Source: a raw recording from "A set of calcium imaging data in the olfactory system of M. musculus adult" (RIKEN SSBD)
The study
In vivo two-photon GCaMP imaging of the adult mouse olfactory system, from sensory neurons to mitral/tufted (M/T) cells, comparing activity during nasal airflow alone and during odors at several dilutions.

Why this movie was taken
It is one trial of a series pairing valeraldehyde or benzaldehyde with periodic or continuous airflow. Here the odor is valeraldehyde 1:100 with periodic airflow, one artificial sniff per 0.6 s (odor and airflow inferred from file labels, sniff period also from the series' signals). The filmed structures are thought to be M/T dendrites in olfactory bulb glomeruli (inferred). GCaMP variant not recorded. Both panels show the same 509 x 24 µm strip, 0.66 µm per pixel. Top: fluorescence (gray, lightly smoothed). Bottom: dF/F against the mean of 47-52 s, blurred by 4 µm: black no change, red +30%, yellow +80%, white +150% or more, blue -25%, cyan -50%. 207 frames, 0.106 s apart, each the mean of 3 scans, cover 47.0 to 68.8 s of a 76 s recording. Stimulus times are not recorded; odor onset at about 54 s is inferred from sampled trials; the end is unknown. No motion or bleaching correction; detector offset not subtracted. The trial was not chosen for its content and may be uneventful.

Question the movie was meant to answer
Does calcium signal in this strip change during periodic airflow and around the inferred odor time, and if so where, when and in which direction?

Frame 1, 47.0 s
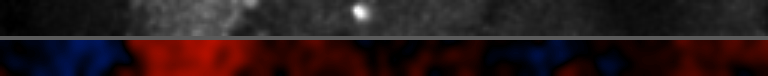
The strip probably crosses several glomeruli of the olfactory bulb, where sensory axons that share one odorant receptor excite the apical dendrites of mitral and tufted cells. GCaMP, thought to be in those dendrites, brightens as calcium enters through glutamate receptors and voltage-gated channels, while periglomerular and short-axon cells can hold the dendrites back. In other work, airflow alone drives part of this circuit, because many sensory neurons respond to mechanical force as well as odor, so each artificial sniff can deliver a pulse of input. The experiment asks what valeraldehyde, expected near 54 s, adds to that rhythm.

At present the dendrites should be receiving airflow without odor. One brighter patch, about 80 µm wide and so the size of a single glomerulus, sits perhaps 15-20% above its 47-52 s mean almost throughout, while the dim tissue on one side is slightly below its own. That shared elevation suggests dendrites of one glomerulus rising together, perhaps in a sniff-driven calcium peak, though one frame cannot separate this from spontaneous activity or slow drift. The compact bright spot, about 10 µm across, may be a cell body or thick dendrite; it stays near its mean, so its brightness probably reflects high indicator content or resting calcium.

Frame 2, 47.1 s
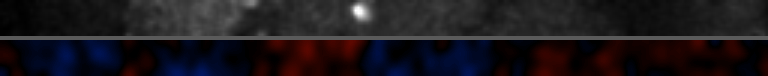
The putative glomerulus loses its elevated calcium signal within about 0.1 s: the whole bright patch goes from roughly 15-20% above its mean to at or slightly below it, while most of the surrounding tissue shifts by only a few percent in mixed directions. So rapid a return makes the slow drift considered earlier unlikely. The compact bright spot stays in place and in focus, which argues against sideways movement, though a small shift in depth remains possible.

If this is calcium, the dendrites have probably passed the peak of a shared, brief input, with sensory axon release falling and pumps and buffers clearing calcium, perhaps helped by periglomerular inhibition. The drop is quick for many GCaMP variants, whose own unbinding often takes longer, so part of it may be noise or motion. A link to the artificial sniff is still a guess: the patch would have to rise again about every 0.6 s.

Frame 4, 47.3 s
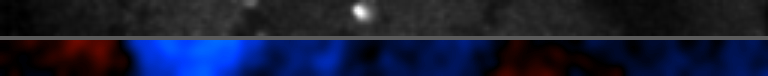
The putative glomerulus keeps losing calcium signal, so its dendrites are probably between bursts of input. Its whole width falls from near its mean to about 25% below it within 0.1 s, then only slightly further, to roughly 30% below. That continued, levelling fall makes noise, suggested earlier as part of the drop, a poor explanation. The patch's borders and the compact bright spot stay put, so sideways movement is unlikely too, although a depth shift is not excluded.

Being below the mean need not be inhibition: the 47-52 s reference would include any active peaks, so these dendrites may simply be returning toward rest as sensory axons release less glutamate and pumps clear calcium. Periglomerular inhibition could speed this, but the frames cannot show it. Neighbouring tissue changes far less, some slightly down and some slightly up, so the swing belongs mainly to one glomerulus. Recovery near 47.6 s would support sniff locking.

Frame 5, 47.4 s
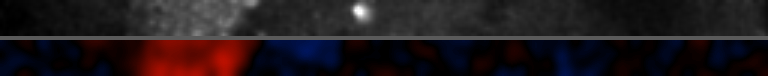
The putative glomerulus has probably received a new burst of excitation: its dendrites go from about 30% below their mean to roughly 10-25% above it within 0.1 s, a gain of well over half the trough signal. The fall took two to three frames, so the rise is faster, as expected when calcium enters in a synchronous burst and is then cleared more slowly. This supports reading the low phase as a trough between bursts rather than lasting suppression.

Adjacent tissue on one side stays slightly below its mean, so the input respects the glomerulus border. Sensory axons carrying one receptor would deliver such confined drive, and in other work external tufted cells and gap junctions help synchronize the dendrites. The unchanged compact spot makes a depth shift less likely.

The rise precedes the predicted 47.6 s, but a peak could still follow there. Sniff locking remains plausible, but needs further cycles.

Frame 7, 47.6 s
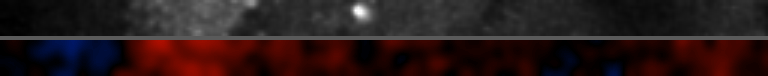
The putative glomerulus completes its burst and begins to clear calcium. Its dendrites keep rising for one more frame, to about 30% above their mean near 47.5 s, then fall to roughly 15% by 47.6 s. The patch was at a similar level and also falling at 47.0 s, so the same phase returns after about 0.6 s, as sniff-driven input would predict. The peak came slightly before the predicted 47.6 s, probably because the first frame was already past its own peak. One cycle still cannot exclude an internal rhythm or breathing-related movement of similar period.

Tissue on the compact spot's side climbs from slightly below its mean to a few percent above and stays there as the glomerulus falls. Light scattered from the patch should fall with it, so this may be weaker, later activity in neighbouring dendrites, though it is near the noise. The dim tissue on the opposite side dips slightly, which is too small to call inhibition.

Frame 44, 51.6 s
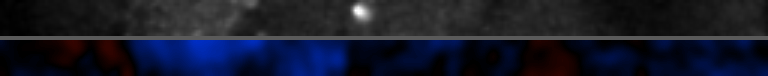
The putative glomerulus is still in the same rhythmic state, with no sign of adaptation or build-up before the expected odor. In the latest cycle its dendrites jump from nearly 30% below their mean to about 15% above within one frame, peak near 25% at 51.1 s, then fall over three frames to a trough just after 51.4 s and are rising again now. Swing size and fast-rise, slow-fall shape match the first cycle. The peaks near 47.5 and 51.1 s lie six 0.6 s periods apart, which strengthens sniff-locked axonal drive. The glomerulus border shifts sideways by no more than about 0.1 µm, so only a depth movement at that period remains as a mechanical alternative.

The tissue toward the compact spot again lags by about one frame, still low as the glomerulus recovers, which favors weaker, later input there over scattered light. The dim tissue on the other side repeats its small opposite swing, so the earlier dip was probably not just noise; lateral inhibition, delayed input or slight movement in depth could each explain it.

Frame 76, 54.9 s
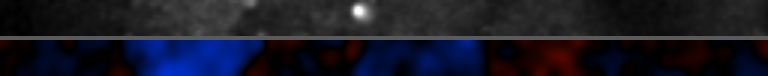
The putative glomerulus keeps its airflow-like rhythm past the expected odor onset, with no clear added response yet. Its dendrites go from a trough of about 25% below their mean at 54.4-54.5 s to roughly 20% above within one frame, peak near 25% at 54.7 s, then fall to about 15% below now. Swing size matches the earlier cycles, and the peak comes another six 0.6 s periods after 51.1 s, so the timing also holds.

Perhaps valeraldehyde has not yet reached the epithelium, or this glomerulus's receptor binds it weakly. The onset is itself inferred, so the lack of change does not show that the dendrites ignore the odor.

Tissue toward the compact spot peaks about a frame later again, while the dim tissue on the other side repeats its small opposite swing. These repeated offsets point to regional differences in input timing or inhibition, though regular movement in depth could contribute.

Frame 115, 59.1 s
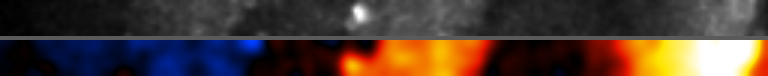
Valeraldehyde has probably reached the epithelium: two further putative glomeruli were recruited together near 55.1 s, within about two frames, as sensory axons whose receptors bind it joined the airflow drive. The region beside the compact spot, earlier only weakly modulated, rises to about 100% in the first odor sniff and 140-150% in later ones, but falls back to about 5-25% between them, so its input remains gated by each sniff. The far glomerulus swings too, yet its center never drops below about 80% between bursts, suggesting that its receptor stays occupied or its dendrites stay depolarized. A small structure touching the spot climbs over several sniffs until its floor is near 40%, perhaps a neurite or second cell accumulating calcium. The quiet gap between the active regions argues against scattered light or a whole-field shift.

The first glomerulus is at first excited as well, with its largest burst, nearly 40%, in the first odor sniff. Its peaks then sink over about 3 s to just below its mean, while its troughs deepen only to about -33%. The tissue toward the spot also loses its positive peaks. Adaptation after that first excitation, or inhibition through short-axon and periglomerular cells, could explain this. The spot-side glomerulus now leads the first by just under a frame, whereas before odor they rose together; in other work odors shift the phase of airflow-driven bursts [PMC12506969].

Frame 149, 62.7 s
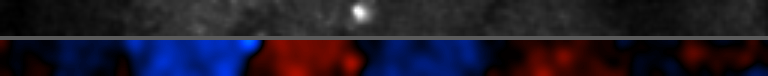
Valeraldehyde's drive has apparently ended: both strongly recruited glomeruli fire a last full burst near 60.7 s and then clear their calcium, while airflow-like input continues. The far glomerulus falls with a time constant of roughly a quarter second and is now about 5% above its mean. The spot-side glomerulus drops below its pre-odor level, to about -15% at 61.5 s and between -15% and -5% in the latest cycle. Since the bursts stayed large and stopped on the same sniff, odor removal fits better than sensory-neuron adaptation or presynaptic inhibition of their axons. The structure touching the spot clears calcium more slowly and still reaches about 20%.

The first glomerulus still cycles every 0.6 s or so. Its peaks had sunk to about -8% at 60.1 s, rose to about +8% at 61.4 s just as its neighbors fell silent, then slipped back to -5%. Release from lateral inhibition may explain the brief rise, but the weakness returns while those neighbors are quiet. The latest swing, from about -33% to -5%, is just over half the pre-odor one. Adaptation or longer-lasting inhibition fits better; bleaching alone should shrink trough and peak proportionally. The tissue between it and the spot, damped during the odor, now swings from slightly below its mean to about 13% above, more than before odor, and peaks slightly later, so airflow drive has not failed everywhere.

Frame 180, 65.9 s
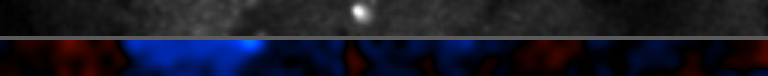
The circuit is slowly returning toward its airflow-driven state. In the first glomerulus, the dendrites still fall to about 35-40% below their mean between bursts, but their peaks now reach roughly the mean, up from about -5%. Their swing has grown to about three-quarters of its pre-odor size, still with a fast rise and slower fall. Bleaching cannot explain a recovery, so reversible adaptation of the sensory axons or fading inhibition fits better, although a shift in depth could contribute.

The spot-side glomerulus no longer stays depressed: it moves from about -10% to a few percent above its mean, near its weak pre-odor rhythm. The far glomerulus also stays close to its mean, and the structure touching the spot has dropped to about +10% at most, as expected of slow calcium clearance.

The tissue between the first glomerulus and the spot still peaks about a frame later, and its peaks stay near 13%, above their pre-odor level. The dim tissue on the opposite side still swings the other way, so that offset has outlasted the odor response.

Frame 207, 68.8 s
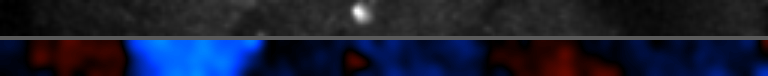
The circuit has moved further back toward its airflow-driven rhythm. In the first glomerulus, bursts now lift the dendrites from about 35-40% below their mean to roughly 10% above, with the latest peak near 68.5 s before calcium falls again. The swing is about three-quarters or more of its pre-odor size, so whatever weakened it is wearing off over seconds. Fading axonal adaptation or inhibition both fit.

The spot-side glomerulus has regained its pre-odor rhythm, from about -8% to +9%. It rises with the first glomerulus or slightly ahead, while the tissue between them peaks a frame later. The tissue past the spot-side glomerulus and the dim tissue on the opposite side swing the other way, the former with peaks near 10%, well above its pre-odor level. Such fixed phase differences may reflect input delays or inhibition, though sniff-locked movement in depth remains possible.

The compact spot dims on one side for about 0.3 s near 68 s and recovers, while the border of the first glomerulus holds still. This is therefore a local event, perhaps a small tissue displacement, and not a whole-field shift. The structure touching it is otherwise only a few percent above its starting level, so its calcium has nearly cleared.

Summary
Sensory axons sharing a receptor drive mitral and tufted dendrites within each glomerulus, and GCaMP reports the resulting calcium. Before odor, one putative glomerulus cycled every 0.6 s between about -28% and +26% of its mean. Its fast rise and slower fall, unchanged from 47 to 54.9 s, suggest axonal bursts with each artificial sniff. Near 55.1 s a spot-side and a far glomerulus were recruited together. Each fired ten large bursts at sniff spacing until about 60.8 s and then cleared its calcium within about a second, the spot-side one undershooting to about -15%. The spot-side bursts grew from 100% to 140-150% and fell nearly to baseline between sniffs, while the far glomerulus's center stayed above about 80%. Valeraldehyde probably added receptor-specific input that airflow still gated. Bursts stayed large until both glomeruli stopped on the same sniff, so odor removal explains the end better than adaptation. The first glomerulus had its largest burst, nearly 40%, in the first odor sniff and then weakened: its peaks were just below the mean around 59 s, -8% at 60.1 s, briefly +8% at 61.4 s, -5% around 62.5 s and +7 to +10% by 68 s. Adaptation or lasting inhibition could explain this reversible loss.

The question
The movie answers largely yes. Calcium changes at the airflow period, mainly in the first glomerulus, before, during and after the odor response. In two companion trials with continuous airflow this pre-odor rhythm is absent (amplitude below 1%, against 26% here), so it depends on the periodic airflow. Around the inferred odor time, two other glomeruli increase strongly, from about 55.1 to 61 s. The first glomerulus rises for the first odor sniffs, then decreases and only partly recovers by 68.8 s. Direction, place and time are clear. A second valeraldehyde trial repeats this pattern and benzaldehyde gives a different one, which favors an odor-specific effect. Attribution is still not proven, because stimulus times are unrecorded and no blank trial was seen. Sideways movement is too small to explain the rhythm; a small sniff-locked depth shift is not excluded, but would hardly give the large, confined increases.

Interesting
1. The airflow-driven glomerulus is first boosted by the odor, then weakened for seconds after its neighbors quiet, apart from a brief rebound at 61.4 s. This could be adaptation of its sensory neurons or lasting inhibition. In other work, suppression of mitral/tufted cells largely survives GABA-B block (PMC8578712), so presynaptic inhibition is not the leading choice. The weakening is certain and repeats in the second trial; its cause is not known. Image the axons, run blanks, and block glomerular inhibition locally.

2. Tissue flanking the spot-side glomerulus is more active after the odor than before it. On one side, peaks go from about +8% to 0 during odor and +13% afterward; on the other, from about 3% to 10%. The repeat trial shows the same, and under continuous airflow the same places rise slowly by about 10-15%. Rebound from inhibition or an odor-off response could explain this. I am fairly sure of the pattern, not of the cause. Vary odor duration, and image inhibitory cells and axons.

3. Neighboring regions keep fixed offsets: the tissue toward the spot lags the first glomerulus by just under a frame and the dim tissue swings oppositely, while the spot-side glomerulus moves from in step to just under a frame ahead during odor. These offsets vanish with the rhythm under continuous airflow, so they are sniff-locked. Delayed input, lateral inhibition or depth movement could cause them. Use faster imaging with a calcium-insensitive marker, change the sniff period, and silence short-axon cells.

